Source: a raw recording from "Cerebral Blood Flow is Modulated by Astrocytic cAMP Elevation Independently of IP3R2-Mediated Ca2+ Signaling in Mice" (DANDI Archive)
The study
Astrocytes wrap the brain's blood vessels. The authors ask whether a rise in astrocyte cAMP changes vessel diameter, and whether that needs calcium release through the IP3 receptor type 2 (IP3R2). Mouse cortical astrocytes express, by AAV, bPAC, a bacterial enzyme that makes cAMP under blue light.

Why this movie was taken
It is one of many recordings, not chosen for what it shows; wild-type mice, other knockouts and startle sessions serve as comparisons. This is an awake female IP3R2 knockout, 14 weeks, with bPAC in astrocytes. The somatosensory cortex is seen from above with a one-photon macroscope. Left panel: a red astrocyte calcium indicator, brighter when calcium rises; vessels are dark and single cells are not resolved. Right panel: smoothed brightness change from the first 14 s (mid-grey none, white brighter, black dimmer; -20% to +20%). Blue light is on from 14.2 to 15.2 s; the even flash then is light leaking into the camera. The clip is an excerpt, 0 to 89.4 s, 0.6 s per frame (3 raw frames averaged). Blood volume, movement and bleaching also change brightness; motion and bleaching are not corrected. Scale not recorded; the view may be rotated or mirrored.

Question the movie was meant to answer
Without IP3R2, does the astrocyte calcium signal or the appearance of the vessels change after the blue-light pulse, and if so when and where?

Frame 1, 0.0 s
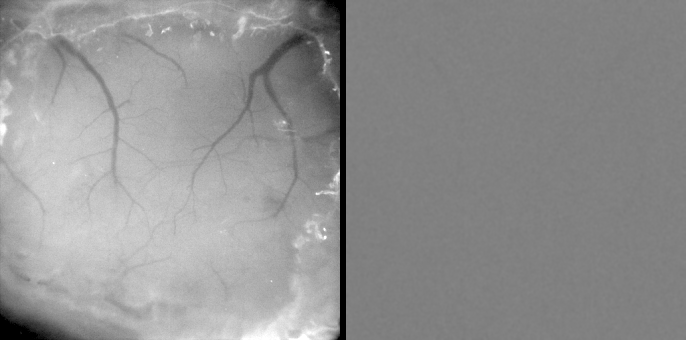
Astrocytes fill this patch of awake somatosensory cortex, and their endfeet sheathe nearly all the vessels inside the tissue. Their pooled calcium-indicator fluorescence makes the diffuse glow, while blood in the branching surface vessels absorbs light and leaves them dark. Two thick trunks taper into fine branches that converge on the middle of the window; one view cannot securely tell arteries from veins.

In normal astrocytes, transmitters such as noradrenaline drive IP3 production, and IP3R2 releases calcium from the endoplasmic reticulum. Calcium and cAMP can both prompt astrocytes to release vasoactive signals, and smooth muscle then sets arterial diameter. This mouse lacks IP3R2, so that main release route is gone, although calcium entry across the plasma membrane and other stores remain. At 14.2 s, blue light will make bPAC produce cAMP inside the astrocytes, testing whether calcium or vessel calibre can still change without IP3R2.

For now the system is at rest, before any stimulus. The change map is almost uniformly mid-grey, including the close-up region, so no patch of astrocytes departs clearly from its baseline average and no vessel outline stands out. Because this frame belongs to that baseline, the flatness shows a steady start, not an absence of calcium activity.

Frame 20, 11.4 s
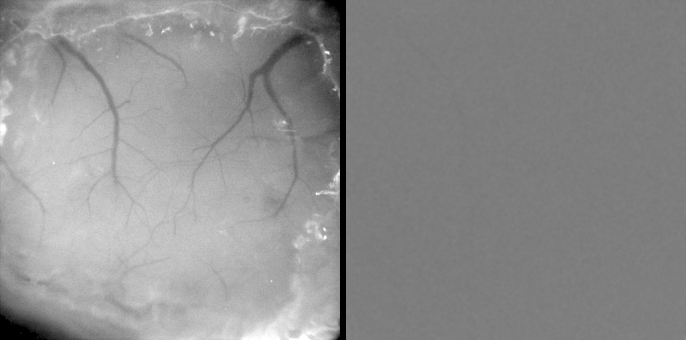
The astrocytes and vessels hover around their resting state, with bPAC not yet driven by the blue pulse. No local patch of astrocytes brightens and stays bright, and the dark blood columns keep their course and width.

The baseline does fluctuate, in both directions. The whole cortex lifts by about 1.5% at 3.6 s, dips to about 1% below its average near 5.4 s, and lifts again by just under 1% at 7.8 s before settling by 9.0 s. The trunks swing with it and slightly ahead of it: they turn paler than the tissue beside them near 3.0 and 7.2 s, and darker at 4.8 to 5.4 s. Calcium release through IP3R2 cannot be the cause in this knockout. Blood volume rising and falling fits, as awake mice show spontaneous, irregular vasomotion at 0.1 to 0.5 Hz (PMC11023696); a small focus shift could contribute. Evenly added stray light cannot explain the trunks, because they are only about a tenth darker than tissue, yet at 7.2 s they lighten two to three times as much.

Any response must be larger than these swings or outlast them.

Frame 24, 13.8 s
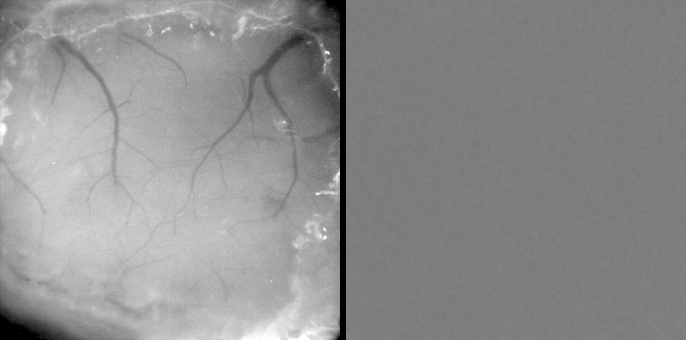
The astrocytes and vessels did not visibly change over these last seconds before the pulse. The pooled calcium signal stays level across the cortex, with no patch of astrocytes rising and no vessel outline emerging in the change map, so even the faint excursions seen earlier do not recur. The trunks and fine branches keep their apparent width.

No blue flash shows yet, so bPAC should still be nearly inactive and astrocyte cAMP at its resting level, although nothing here measures cAMP directly. The steady state also gives no sign of a startle or a bout of arousal just before the light, which in normal mice can raise astrocyte calcium through noradrenaline. Any lasting change that follows would therefore start from a quiet baseline. Calcium events in single cells, or small diameter changes, could still be hidden in this pooled view.

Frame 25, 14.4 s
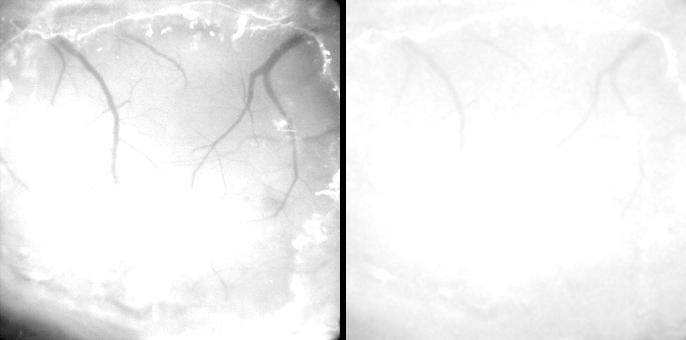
The blue pulse is now on, so bPAC in the astrocytes should be absorbing light through its flavin and starting to turn ATP into cAMP. In other systems it switches on quickly and cAMP builds up over seconds; nothing here shows cAMP directly. The abrupt whitening within one frame is mainly blue light leaking into the camera, so it cannot be read as a calcium rise. It saturates part of the view and could hide any early response.

Where the vessels remain visible, the trunks keep their course and apparent width. They gain proportionally less light than the cortex around them, and fine branches stand out more sharply, probably because haemoglobin absorbs blue light strongly. That is not constriction or dilation. The leak is also uneven, strongest over the middle and one flank, so bPAC may be driven unequally. Because this leak brightens vessels less than tissue, it does not resemble the earlier baseline excursions, when the trunks lightened more.

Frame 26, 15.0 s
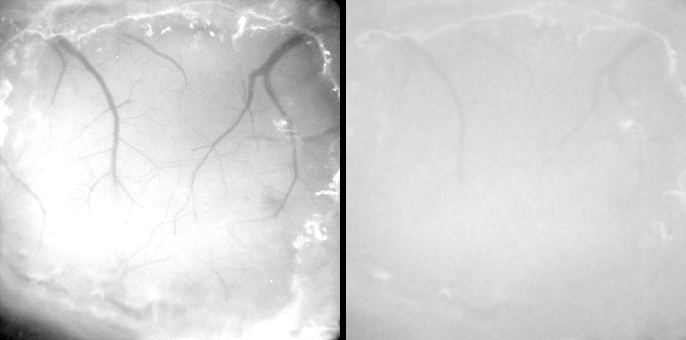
BPAC in the astrocytes has now received nearly all of its blue light and should still be making cAMP. In other work its activated state relaxes over roughly ten to twenty seconds, so synthesis should outlast the one-second pulse, although nothing here measures it.

The cortex dims sharply but stays above baseline. The pulse ends within this averaged frame, so that fall is mostly leaked light going off, not calcium being cleared. The remaining brightening keeps the leak's signature: strongest over the middle and lower cortex, and weaker over the blood-filled trunks than over tissue. It is therefore not yet evidence of an astrocyte calcium rise, though a small one could be hidden. Some red calcium indicators also brighten briefly under blue light, another possible contribution.

As saturation recedes, the fine branches reappear along their earlier courses, and the trunks show no clear change in width. Within the first second, there is no visible dilation or constriction.

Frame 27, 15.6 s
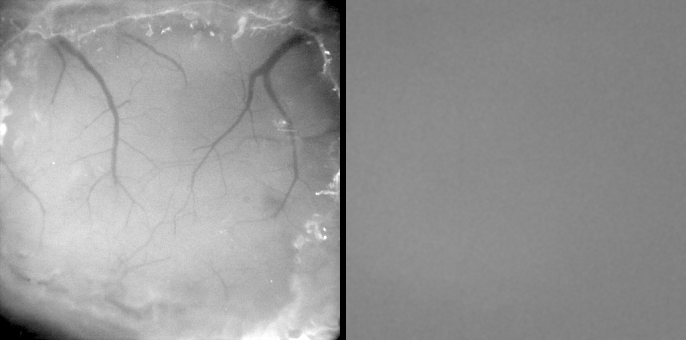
The astrocytes' pooled calcium signal is back almost at its resting level as soon as the blue light is off, so the pulse has not left a large, immediate calcium rise in these IP3R2-lacking cells. Nearly all the excess brightness vanishes within one frame, along with its imprint over the trunks, supporting the earlier reading that it was leaked light.

A lift of perhaps one or two percent remains, spread smoothly and slightly stronger toward one side and the lower cortex. That is no larger than the baseline excursions, so it is not yet a response. A small calcium rise or a brief blue-light effect on the red indicator could both contribute.

The trunks and fine branches keep their width, and no vessel outline appears in the change map. bPAC is probably still making cAMP, and vessel responses generally take a second or more to develop, so this early stillness does not rule out a later change.

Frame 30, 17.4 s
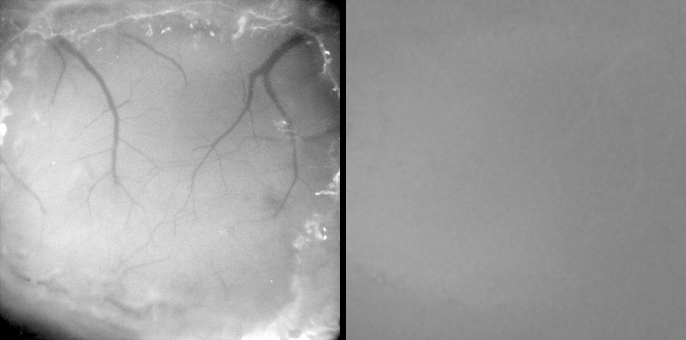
The cortex now brightens gradually. Over about two seconds after the light went off, the lift in the pooled astrocyte signal grows from about 1.6% to more than 3%, reaching nearly 5% in the side and lower cortex that were already slightly raised. Leaked light would not grow after the pulse. Nor would a brief blue-light effect on the red indicator be expected to: in R-GECO1, that artefact decays with a half-life of a second or less (PMC3586699), although the indicator used here may behave differently. The tissue itself is therefore probably changing.

A modest calcium rise is one possibility, since cAMP could promote calcium entry or release through the remaining IP3 receptors. Less blood in the tissue would also let more fluorescence through. The forked trunk and its branch show as a faint pale outline, as would happen if they carried less absorbing blood, but their width does not change. The vessels keep their positions, so sideways movement does not explain so broad and smooth a lift; a focus change is harder to exclude. The lift already exceeds the baseline excursions, but must persist to count as a lasting response.

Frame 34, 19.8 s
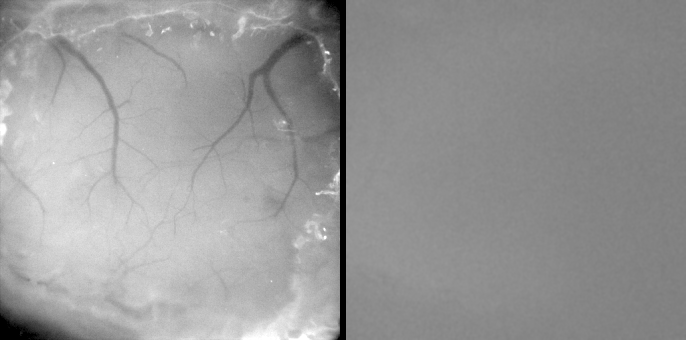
The cortex brightens only briefly. The pooled astrocyte signal peaks near 18.0 s at about 4.6% overall and 6% on the side that rose most, then falls steadily to under 2% by 19.8 s, with a slight residue on that side. The peak is about three times the largest baseline excursion, so it stands out clearly from the background, but it lasts only a few seconds and is not a sustained calcium response.

bPAC is probably still making cAMP, so the signal does not simply follow cAMP. A short calcium rise being pumped out again would fit. So would blood returning to the tissue and absorbing more fluorescence. The vessels do not shift sideways during the rise or the fall, so a settling movement is a poor explanation.

The pale outline of the forked trunk fades, which weakens the case for lasting constriction there. The unforked trunk shows as a barely darker trace at 18.6 to 19.2 s, because it brightens a little less than the tissue beside it, and is lost again by 19.8 s. Neither trunk changes width.

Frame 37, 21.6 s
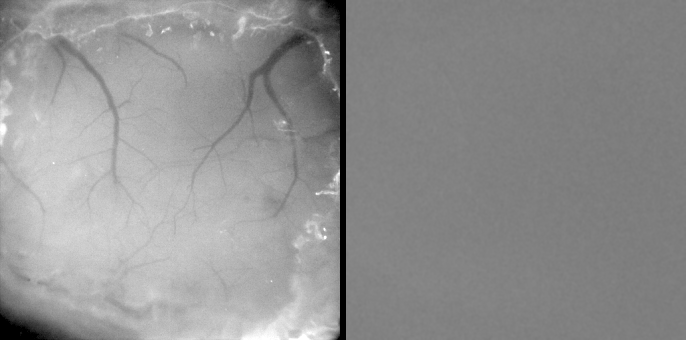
The astrocytes' pooled calcium signal finishes settling to its resting level: the last one or two percent of lift fades smoothly from the side and lower cortex, and by 21.6 s the change map is almost evenly mid-grey. The whole brightening has therefore come and gone within about six seconds of the pulse ending, with no later, larger rise so far.

bPAC is probably still partly active, and cAMP may remain raised, although neither is measured. If so, raised cAMP is not holding bulk astrocyte calcium visibly above baseline in this knockout. That fits loss of the main store-release route, but this animal alone cannot show that the missing IP3R2 is the reason.

The trunks and fine branches keep their apparent width. At most a hairline trace lies along one trunk in the map, too faint to call a calibre change. Slower or smaller vessel responses remain possible.

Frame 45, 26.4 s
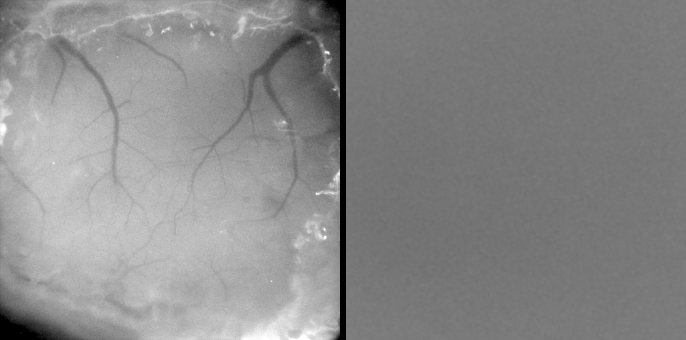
The astrocytes' pooled signal now slips slightly below its resting level, about 9 to 11 s after the pulse. Most of the fall comes between 23.4 and 24.6 s, and the cortex then stays perhaps one or two percent down, a little more over the side and lower cortex that had brightened earlier. A slight fall in astrocyte calcium would fit, but so would more blood in the small vessels of the tissue, absorbing more fluorescence. Bleaching may add to it, though its usual gradual course would not explain most of this drop. The dip is no larger than the baseline excursions, so it must last to count.

Just before, at 22.2 to 23.4 s, both trunks show as faint pale outlines, then fade by 24.6 s. This repeats the pre-pulse pattern, so the outline at 17.4 s is weaker evidence for a vessel response. The trunks keep their width, and no dark outline suggests they dilated.

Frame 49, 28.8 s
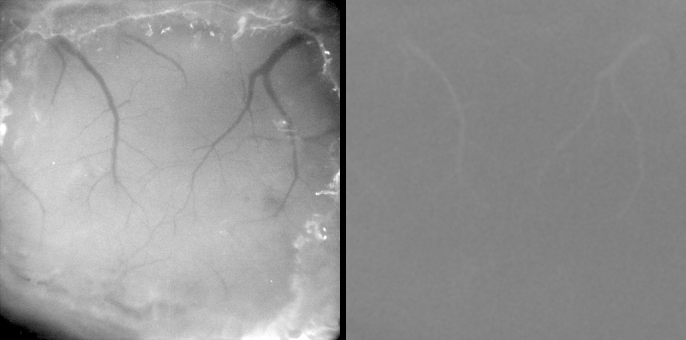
The two surface trunks now become paler relative to the cortex around them, as slight narrowing or less absorbing blood would make them. Their outlines emerge gradually in the change map from 27.0 s, first along the unforked trunk, and by 28.8 s both trunks and several branches show, about 14 s after the pulse. Through 28.2 s the cortex itself stays slightly below baseline, so evenly added stray light does not easily explain this gradual part.

Between 28.2 and 28.8 s the whole cortex steps up to about baseline or just above, ending the dip, and the outlines strengthen. That abrupt, even step resembles the pre-pulse excursions and could be stray light or a blood-volume swing; no local astrocyte calcium rise accompanies it.

Lingering cAMP could be altering vessel tone without a bulk calcium rise, but that is a guess. The trunks show no measurable width change, a small focus shift remains possible, and the outlines must persist to count.

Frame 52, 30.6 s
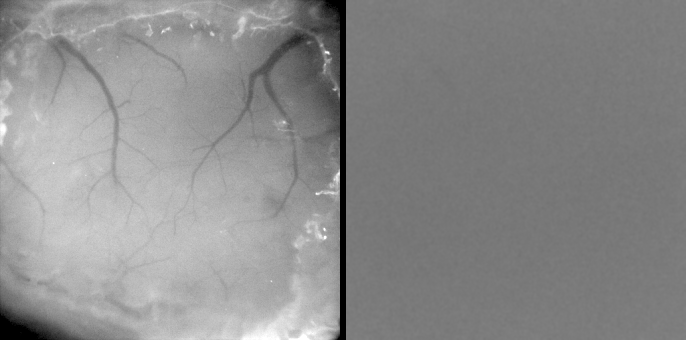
The surface trunks lose their slight pallor, so the possible narrowing or loss of absorbing blood lasted only about three seconds. Their outlines persist in the change map at 29.4 s, leave barely a trace at the forked trunk by 30.0 s, and are gone by 30.6 s. Over the same second the whole cortex slips evenly back to one or two percent below baseline.

Because trunks and cortex fall together, with no patch of astrocytes leading, a shared cause is more likely than local calcium clearance: a small swing in blood volume, or a flicker of light. Similar pale outlines came and went before the pulse and again near 17 and 23 s, so this one probably belongs to that recurring background, perhaps spontaneous vasomotion, rather than to cAMP.

About 15 s after the light, bPAC activity has probably declined, although cAMP may linger. The trunks keep their apparent width, so neither a lasting calcium rise nor a lasting calibre change is visible.

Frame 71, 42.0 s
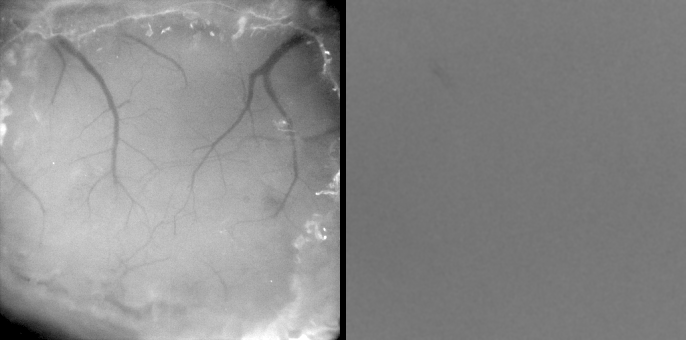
A short stretch of the unforked trunk, just beyond its thick end, now widens. From about 31 s its apparent width is some 6 to 7% above baseline, and by 37 to 42 s, up to 27 s after the pulse, about 10%. The next stretch downstream gains roughly 4 to 5%, while the far end of this trunk and the forked trunk gain little or nothing. In the change map this shows as a darker streak, visible by 37.8 s, with both margins of the vessel darkening. The tissue has not shifted sideways, and the vessel image grows wider without becoming fainter, so neither displacement nor blurring explains it well. Local dilation fits best, although slight loss of fluorescence from astrocytes beside the wall could look similar. Spontaneous vasomotion or a late effect of cAMP could each be the cause.

The astrocytes' pooled calcium signal stays one or two percent low, apart from brief, even lifts near 36.0 and 39.6 s. Both trunks pale around those moments, partly hiding the streak, as in the pattern seen before the pulse. Bleaching, more absorbing blood or slightly less calcium could explain the deficit. No late calcium rise appears.

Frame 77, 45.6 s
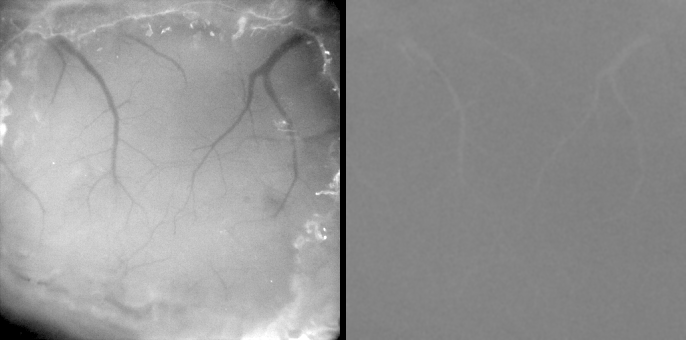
The surface vessels go pale together again, about 30 s after the pulse, as they would if they held slightly less absorbing blood. Faint outlines of both trunks and their branches emerge by 45.0 s, while the cortex is still slightly low. By 45.6 s the outlines are stronger, a smaller vessel between the trunks shows too, and the whole cortex has lifted evenly to perhaps half a percent above baseline.

No patch of astrocytes leads the lift, so it does not look like a local calcium rise. Episodes like this have recurred irregularly, some 4 to 10 s apart, since before the pulse. That lies within the 0.1 to 0.5 Hz range of spontaneous vasomotion seen in awake mice (PMC11023696), though a small focus shift could also contribute, so a late cAMP effect is not needed.

The dark streak on the unforked trunk weakens through 44.4 s and is lost as the trunk pales, but the stretch beneath it remains about 9% wider than at baseline. The general pallor therefore masks the local dilation without reversing it: the vessel holds its wider calibre while the blood column everywhere looks lighter.

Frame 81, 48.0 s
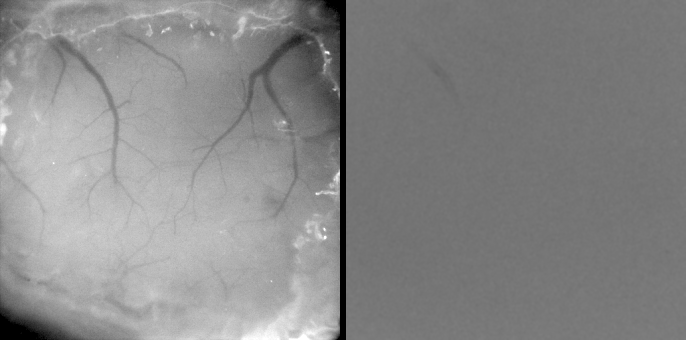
The surface vessels lose their pallor within about a second, and the widened stretch of the unforked trunk then shows dark again, as it would if that segment held more blood than at rest. The pale outlines are almost gone by 46.2 s. A faint dark speck appears near the trunk's thick end and lengthens along the vessel through 48.0 s, about 33 s after the pulse.

The width of this stretch hardly changes meanwhile, staying about 7 to 10% above baseline. The streak thus lengthens mainly because the pallor lifts from an already dilated segment, not because a new dilation begins. The forked trunk shows no matching streak, which argues against a rise in blood volume in every vessel, and the tissue has not shifted sideways, which argues against drift. Local vasomotion or a late cAMP effect could each sustain the dilation; nothing here separates them.

The cortex meanwhile slips evenly to about two percent below baseline, mostly in the last step. No astrocyte patch leads, so this is not a local calcium event; blood volume, bleaching or light could contribute.

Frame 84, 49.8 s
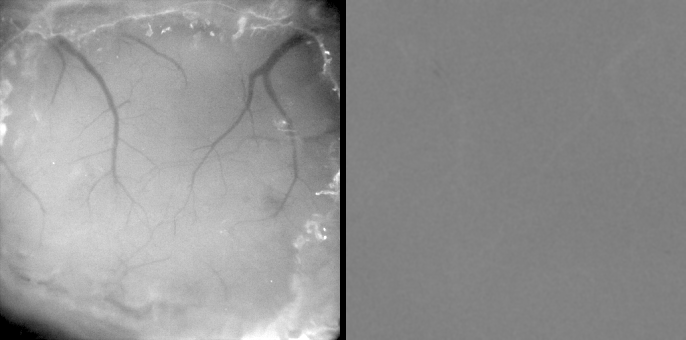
The surface vessels turn faintly pale again about 35 s after the pulse, as they would if they held slightly less absorbing blood, while the cortex recovers evenly from about two percent below baseline to roughly baseline over just under 2 s. The unforked trunk pales first, along its lower stretch by 49.2 s, and the forked trunk and a branch follow by 49.8 s. This comes about 4 s after the last such episode, so it fits the irregular background present before the pulse, perhaps spontaneous vasomotion, better than a late cAMP effect.

The dark stretch near the unforked trunk's thick end shrinks to a speck but does not quite vanish. The vessel there is still about 9 to 12% wider than at baseline, and it has not moved sideways, so the dilation persists beneath each passing pallor. The rest of that trunk and the forked trunk stay close to their resting width. No astrocyte patch leads the recovery, so there is still no sign of a local calcium rise to match the dilated spot.

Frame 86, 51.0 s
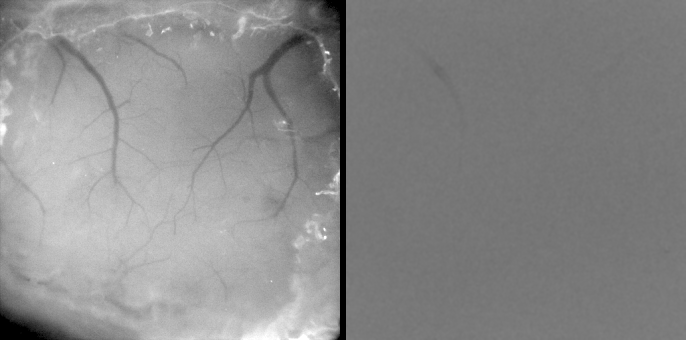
The unforked trunk darkens along its length as the cortex dims, as both would if the trunk and the small vessels in the tissue held slightly more blood. The pallor of the trunks is largely gone by 50.4 s, leaving the dark speck near the thick end of the unforked trunk. Over the next 0.6 s, about 36 s after the pulse, the cortex drops evenly to about 1.5% below baseline. The speck lengthens into a streak that follows the trunk farther than before, fading downstream.

The same pairing occurred at 48.0 s. The trunk thus tends to pale when the cortex lifts and darken when it dips, which suggests a shared fluctuation such as vasomotion, superimposed on the local dilation: the speck marks a stretch that remains about 10% wider than at baseline throughout. The forked trunk barely darkens, so uniform light loss alone is a poor explanation, and the tissue has not shifted sideways. No astrocyte patch leads the dip, so the dilation still has no matching calcium signal, and whether cAMP or chance vasomotion produced it remains open.

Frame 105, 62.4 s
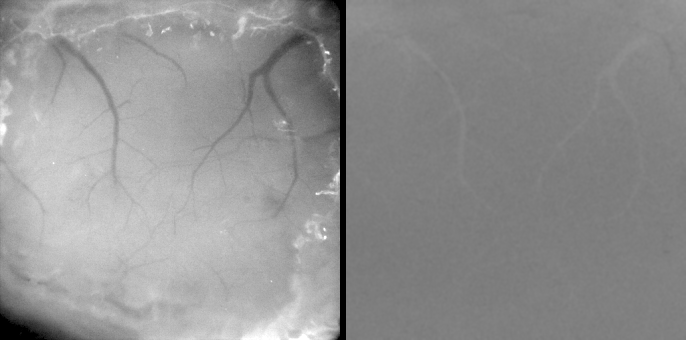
The widened stretch of the unforked trunk reaches its greatest calibre, about 14% above baseline at 55 to 57 s, some 40 s after the pulse, and then eases to roughly 7 to 9% by 62 s. The dark mark on it splits into two fine parallel lines, one along each margin, while the middle of the vessel hardly changes. That is what dilation produces: blood now occupies a strip on either side that used to be fluorescent tissue. A sideways shift would darken one margin and lighten the other, and the tissue did not shift through 60.6 s. The change is local, because the far end of the trunk is, if anything, one to three percent narrower and the forked trunk keeps nearly its resting width. Relaxing smooth muscle would fit, if this vessel is an artery. A late cAMP effect or spontaneous vasomotion could each drive it.

The astrocytes' pooled signal stays one to two percent low for most of this interval. By 62.4 s the cortex has lifted to roughly baseline, and both trunks and their branches pale together, hiding the mark, as in the pre-pulse excursions. No astrocyte patch leads this lift.

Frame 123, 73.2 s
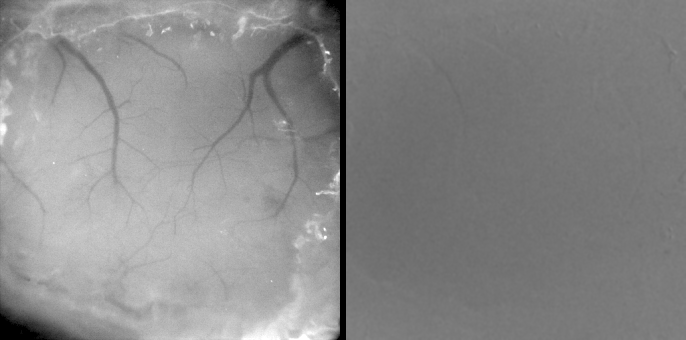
The tissue moves slightly at 63.0 to 64 s, and the surface vessels pale strongly around it. All vessels shift together, first one way and then back past their starting line, leaving an offset of about 3% of the unforked trunk's width, perhaps because the mouse moved. The pallor and cortical lift peak at 63.0 s and fade by 63.6 s. Both trunks, side branches and the small vessel between them pale again at 65.4 to 66.6 s while the cortex is one to two percent low, so evenly added light does not explain that episode. Neither trunk clearly narrows, so less absorbing blood or a small focus change fits better than constriction. The pallor is largely gone by 67.8 s.

A thin dark line then appears on the unforked trunk with a paler margin beside it. This is mostly the offset, as paired light and dark edges on fixed features at the window rim show. The earlier two-sided darkening came before any shift. The dilated stretch itself shrinks, from about 9% to about 3% above baseline width by 73 s.

At 73.2 s, 58 s after the pulse, the cortex is about two percent low, most around the unforked trunk, through bleaching, more tissue blood or lower calcium. No late calcium rise appears.

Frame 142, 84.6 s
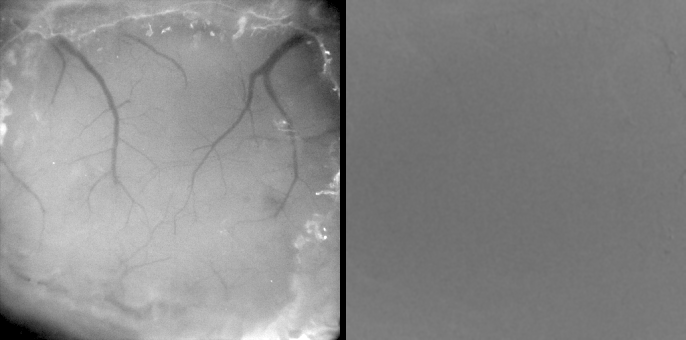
The astrocytes' pooled calcium signal stays low and shows no late rise up to about 70 s after the pulse. The cortex remains around two percent below baseline, apart from partial, even recoveries near 76.2 and 79.2 s that reverse within about a second. No patch of astrocytes leads in either direction. Bleaching could explain the slow deficit but not these reversals, for which a swing in tissue blood volume or in light is likelier.

Both trunks turn faintly pale during the lifts and darken as the cortex dips at 77.4 and 80.4 s, again matching the pre-pulse background. The thin dark line on the unforked trunk is clearest at 77.4 and 80.4 to 82.8 s but nearly lost by 84.6 s. The tissue keeps a steady small offset from its baseline position throughout, so the line's coming and going does not need back-and-forth movement. More likely the offset draws one dark margin, which the swings in blood then strengthen or hide. The stretch that had dilated is now only about 2 to 4% wider than at baseline, apart from a brief 5 to 7% at 82.2 to 82.8 s, so its dilation has largely reversed. The forked trunk keeps its width.

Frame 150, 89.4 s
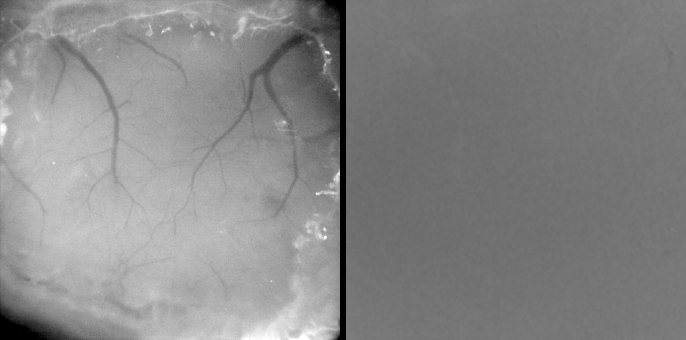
The surface vessels go through one more brief pale episode, and the astrocytes' pooled calcium signal ends about two percent low, some 74 s after the pulse. The trunks begin to pale at 85.2 s while the cortex is still dim. By 86.4 s both trunks and their branches stand out as the cortex lifts evenly, and at 87.0 s the unforked trunk's pallor has nearly gone although the cortex has barely dimmed. Because trunks and cortex do not keep exact step, stray light alone fits poorly; spontaneous vasomotion or a small focus change is likelier. The once-dilated stretch of the unforked trunk ends only a few percent wider than at baseline.

Overall, the pulse was followed by a brief brightening, peaking at about 4.6% near 18 s and gone by 21.6 s, whose source remains uncertain, and by no sustained calcium rise. One short stretch of the unforked trunk then widened slowly from about 31 s, peaked at about 14% near 56 s and largely recovered, without a matching calcium signal. That could be a late cAMP effect or chance local vasomotion. No general dilation or constriction followed. This fits loss of IP3R2 but cannot prove that it is the reason.

